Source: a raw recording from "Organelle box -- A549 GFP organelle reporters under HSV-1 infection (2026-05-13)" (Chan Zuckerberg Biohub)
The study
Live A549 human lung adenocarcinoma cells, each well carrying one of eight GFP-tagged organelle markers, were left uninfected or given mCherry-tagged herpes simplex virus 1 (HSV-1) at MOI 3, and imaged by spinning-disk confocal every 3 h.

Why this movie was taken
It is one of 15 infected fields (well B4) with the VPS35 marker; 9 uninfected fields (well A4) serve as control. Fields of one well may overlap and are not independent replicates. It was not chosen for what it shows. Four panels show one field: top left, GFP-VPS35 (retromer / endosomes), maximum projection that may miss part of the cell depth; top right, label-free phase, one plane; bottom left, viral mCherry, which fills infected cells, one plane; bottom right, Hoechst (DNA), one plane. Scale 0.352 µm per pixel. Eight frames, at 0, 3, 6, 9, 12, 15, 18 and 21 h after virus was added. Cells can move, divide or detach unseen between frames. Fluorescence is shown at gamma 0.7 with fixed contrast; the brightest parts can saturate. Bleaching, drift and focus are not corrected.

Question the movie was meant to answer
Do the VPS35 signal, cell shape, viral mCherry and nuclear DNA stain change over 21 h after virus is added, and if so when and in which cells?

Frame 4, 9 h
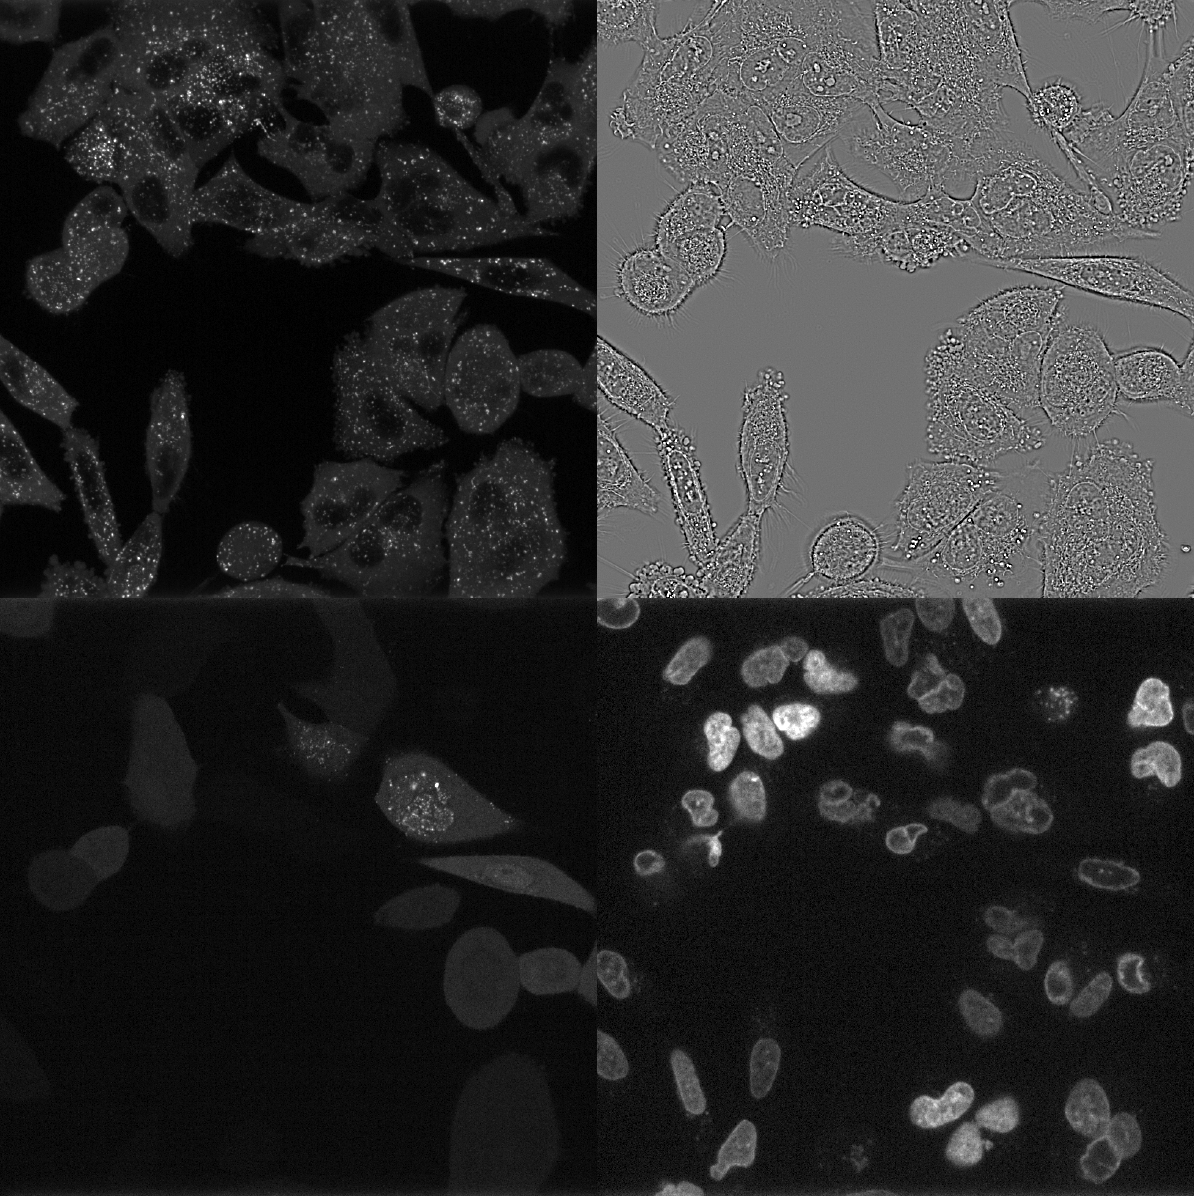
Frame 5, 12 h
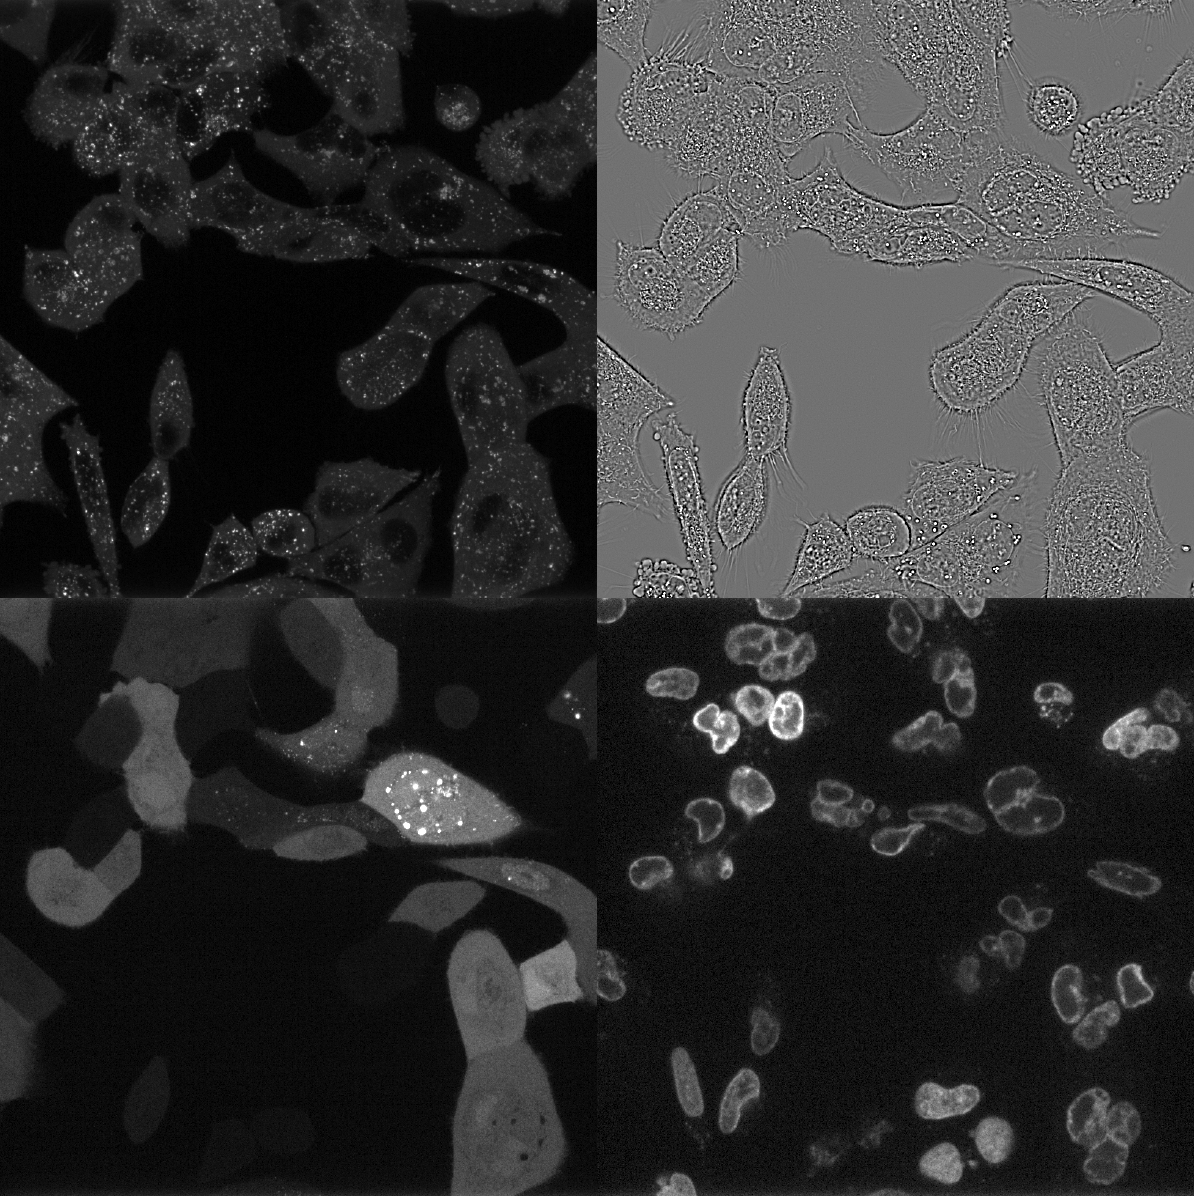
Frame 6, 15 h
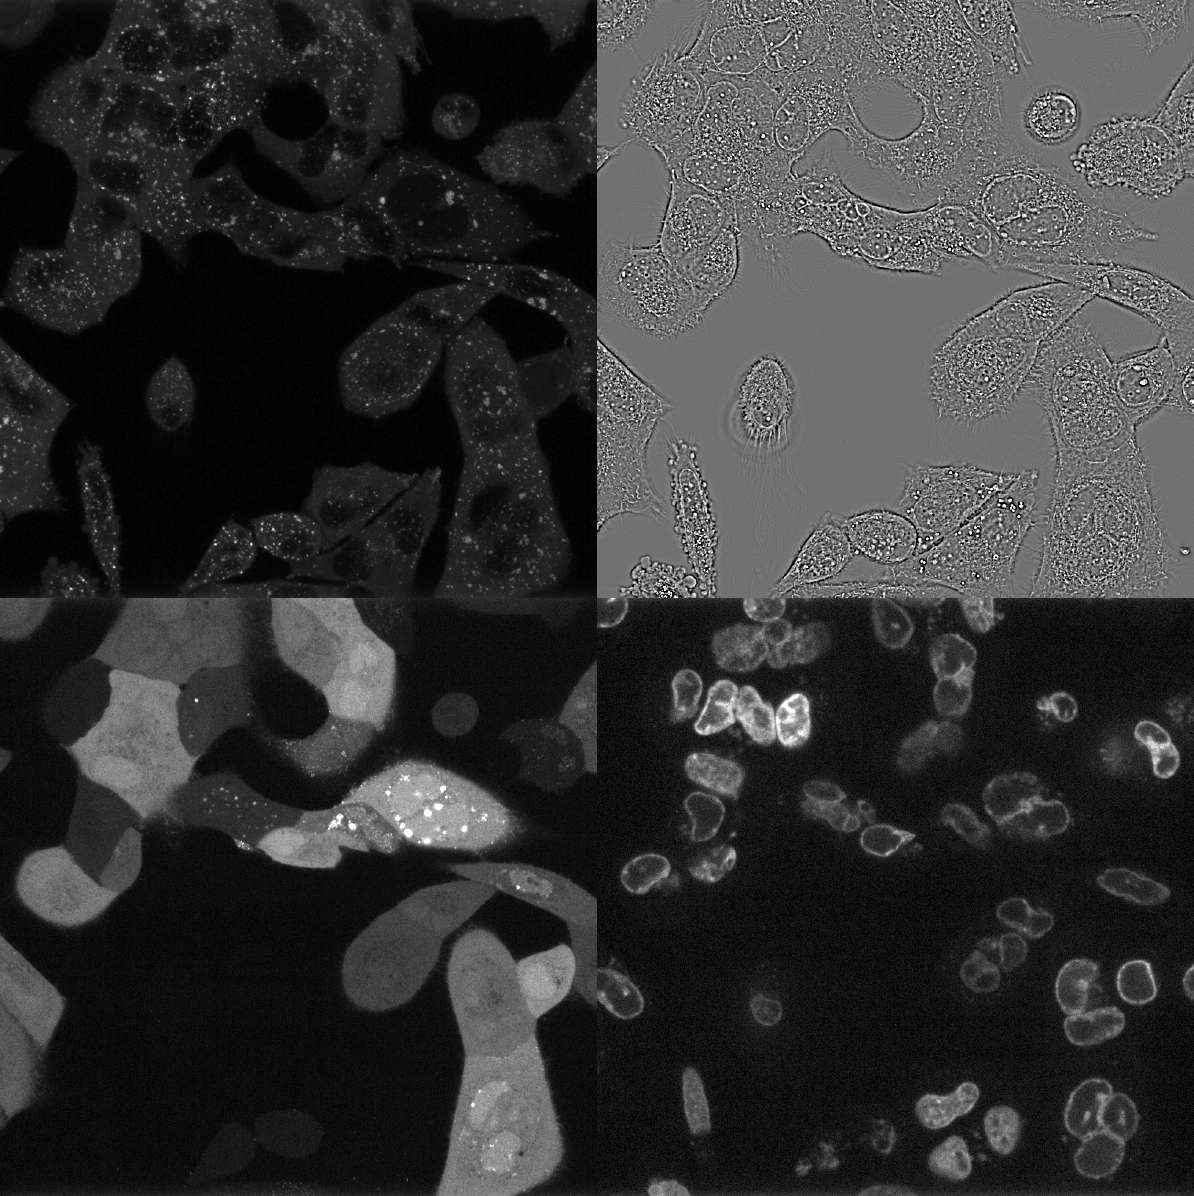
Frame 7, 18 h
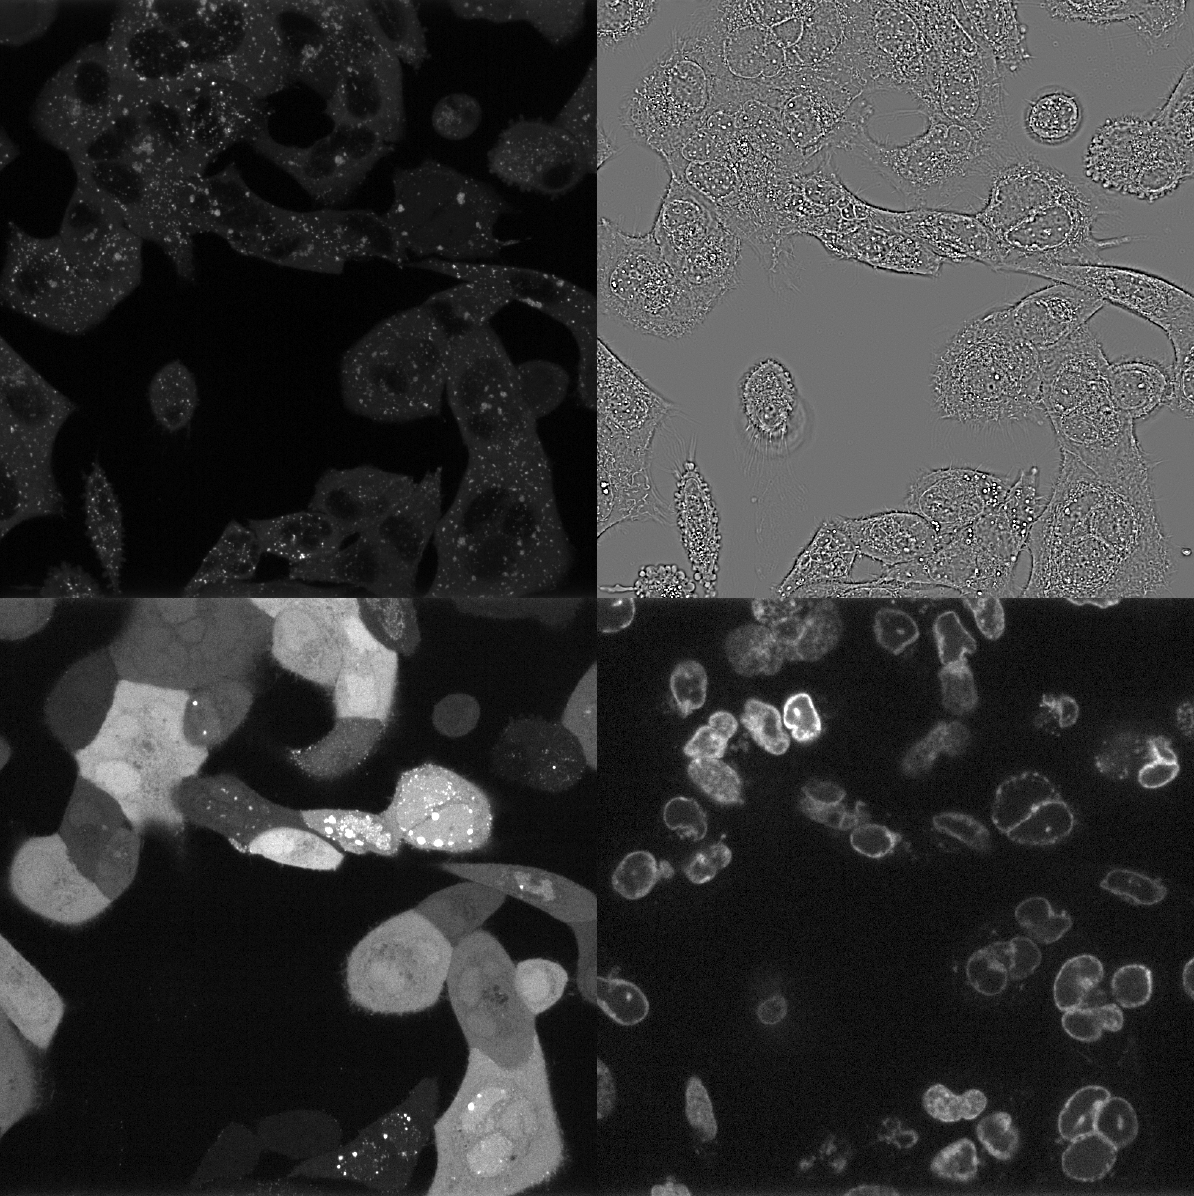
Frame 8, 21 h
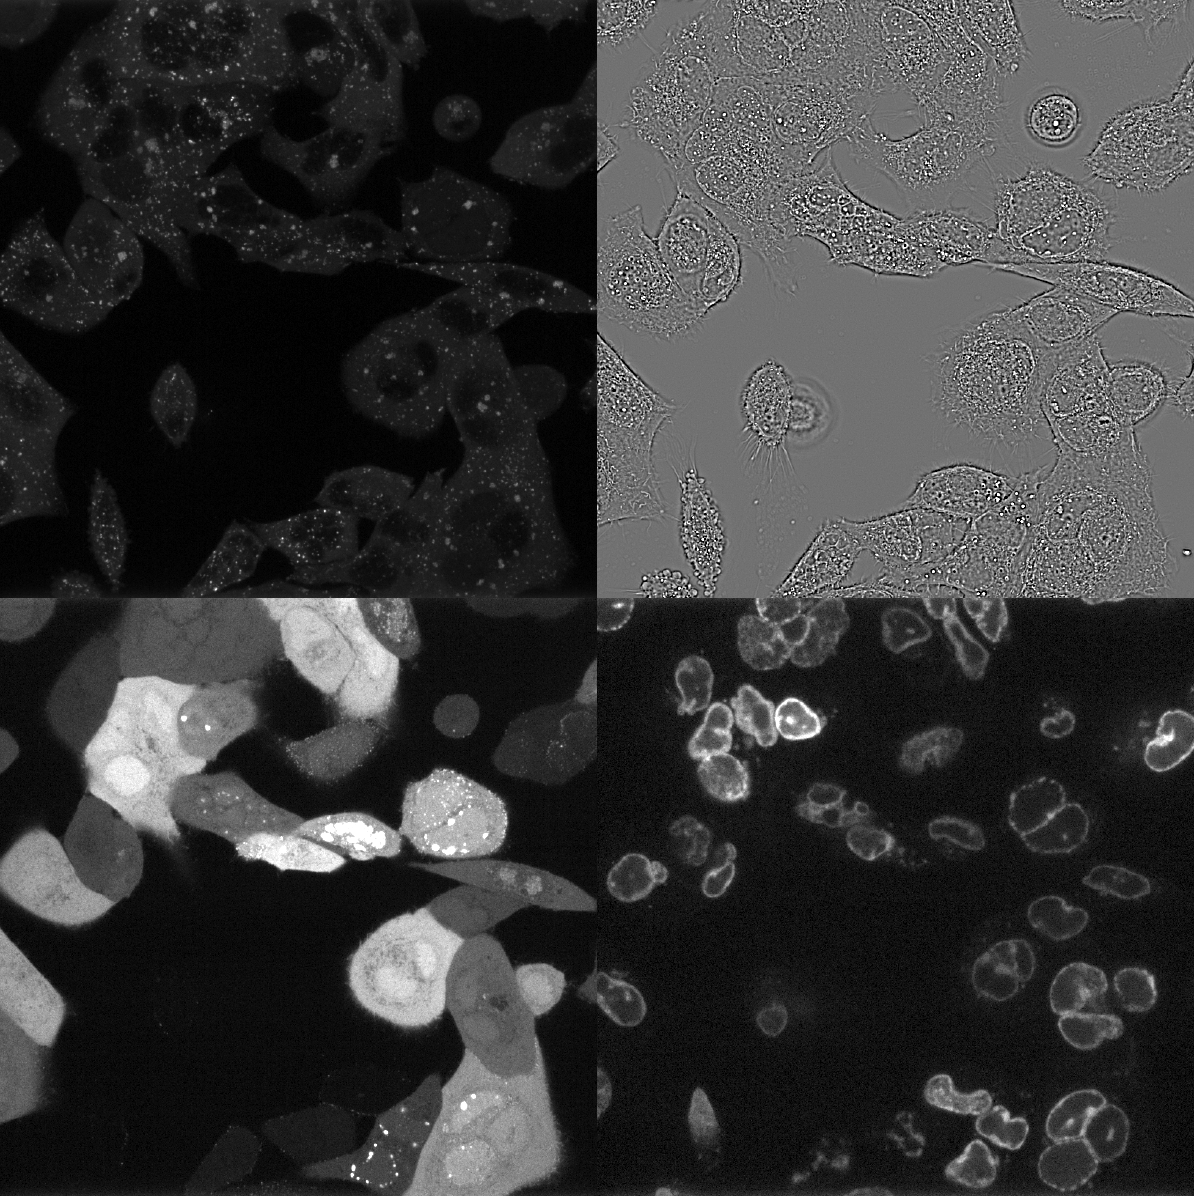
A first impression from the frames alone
Diffuse and punctate mCherry look like two alternative states, not ordered by expression level. Seen: some of the brightest cells stay largely smooth to 21 h, while dim cells carry discrete bright puncta, including a hook-shaped cell already punctate at 9 h and a small cell with a couple of puncta that persist from 15 to 21 h. If assembly depended only on total reporter concentration, bright cells should form puncta first. Inference: assembly may need a late viral partner, a stalled egress step or a particular host state, or the virus stock may mix reporter forms (tagged structural protein versus free mCherry).

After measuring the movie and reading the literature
Viral mCherry clumps early in some cells only
In herpesvirus-infected lung cells the red viral label clumps, mostly in the nucleus, in a minority of cells almost as soon as it appears, while some neighbours grow much brighter and stay smooth; the pattern is graded rather than two clean states, and its cause was not tested.

What cannot be settled here comes first. The tagged protein is not named, mCherry is a single slice, and all infected fields come from one well. Cause is therefore untested, and two discrete states are not shown: the final spot scores form a continuum.

As herpes simplex virus takes over these lung cells, its mCherry label fills the cell. In a minority it also gathers into bright clumps: 26 of 115 mCherry-positive nuclei at 21 h over four fields. The first reader's examples hold. The star-shaped cell rises from 52 to 831 units without a clear spot, while its small neighbour has a strong punctum at 112. All three other infected fields opened show the mixture; the one uninfected field opened shows none.

Timing is the most useful result. Of 20 tracks called punctate I rejected three by eye. In 16 of the other 17, puncta are visible by a diffuse level of about 165. Of the 11 brightest never-punctate tracks viewed, 10 stayed smooth to final levels of 341-768. Over 63 tracks, 13 of 15 early-punctate cells were punctate at 21 h against 17 of 48 early-smooth cells, in the same direction in four of four fields; early level did not predict the outcome (rho -0.06) whereas early spot score did (0.55). Caution: the score was chosen after seeing the data, persistent puncta alone create such a link, and some of the 17 converters are noise or neighbours.

Against the claim, level does matter late. At 21 h it separates punctate from smooth nuclei with AUC 0.76, though only 0.58-0.66 earlier. Only 13 of 63 smooth nuclei outshine the median punctate one, and only 4 of 27 punctate nuclei are dimmer than the median smooth one. Some cells are both bright and punctate.

Bright puncta are nuclear in 364 of 427 cases, against 49% expected from intensity; the share falls to 74% and 69% with lower cuts. That fits a tagged capsid protein, an inference. VP26 fusions form nuclear aggregates that vary with tag, cell type and progress of infection (PMC3432071). What is left as new is the live per-cell comparison with diffuse level.

Could the data format have produced it? Display scaling and noise cannot make the bright puncta, and synthetic spots were recovered in bright smooth nuclei. The single slice could hide puncta in some smooth cells and could explain apparent losses, as in the hook cell, whose nucleus shifts in focus. A mixed virus stock would also look like this. The finding is real, graded, and probably a reporter behaviour rather than new biology.

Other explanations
1. Mixed virus stock (tagged structural protein plus free mCherry or a variant), about 25%. For: the pattern is set early and largely kept (13/15), with bright smooth cells beside punctate ones. Against: continuous spot scores, bright cells with many puncta, and MOI 3 should mix genomes. Needs plaque isolation and sequencing; cannot be run here.
2. Single-plane sampling, about 15%. mCherry is one slice, so puncta above or below it are missed; this could make some smooth cells and some apparent losses (hook cell). Against: the smooth cells' nuclei are in the slice, puncta are mainly nuclear, and ten bright cells stayed smooth over 4-5 frames. Needs stacks; not available.
3. Lysosomal or autophagic mCherry or debris, about 5%; may explain part of the non-nuclear minority. Non-nuclear puncta do not sit on VPS35 spots beyond chance (21% vs 17% of 63; 16% vs 15% of 176). This test is weak: GFP is a projection, mCherry a slice, and VPS35 is not a lysosome marker.
4. Noise, edges, saturation, gamma: under 3% for bright puncta, but they created 3 of 20 false punctate tracks and many weak 'converters'.
5. Sharp concentration threshold, under 5%: early puncta at low L beside smooth cells at much higher L; level still has a late effect.

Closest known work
Nearest: PMC3432071 (passages read). Fluorescent VP26 fusions in HSV-1 form nuclear aggregates, with frequency depending on tag, position, cell type and progression; aggregates often lack capsids; an HSV-1(F) mRFP-VP26 strain aggregates late. Same: nuclear clumps in some infected cells. Differs: tag known; mainly fixed BHK/Vero cells. Left as new: live per-cell comparison of puncta with diffuse level, showing that early pattern predicts late pattern better than level does (63 tracks, one well). The passages I read contain no such plot; I did not read every figure.

PMC4664988 (review, passages read): such aggregates are dead-end capsid-protein clumps; expression level and tag dimerisation both set their formation. Compares viruses, not neighbouring cells.

PMC5977239 (passages read): HSV-2 VP26-mNeonGreen gives nuclear, cytoplasmic-punctate and membrane fluorescence; notes aggregation by earlier fusions and reversion to non-fluorescent virus.

PMC12153267 (passages read): HSV-1 progeny and nucleocapsid maturation begin above a late-protein threshold; different readout.

PMC12716837 (passages read): eYFP-VP26 marks nuclear capsids and extracellular particles; cells progress at different rates.

PMC7948757 (passages read): infection stage varies between cells; gC/gM-mCherry is juxtanuclear, unlike here.

PMC10374626 (passages read): transcript variability independent of virus load.

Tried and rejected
Rejected measures: local-median spot count (counted cell borders), cut of 60 (shot noise), relative cut (penalises bright cells). Rejected claims: a sharp level threshold; two discrete states (continuous scores); puncta on VPS35 endosomes (no excess; weak test); DNA margination as a strong predictor. Withdrawn after hand-checking: onset levels up to 847 and '6 of 20 tracks lose spots', both inflated by false tracks, and the hook cell as clear reversal. Not done: other infected fields; hand-check of all 63 tracks behind the early/late table.

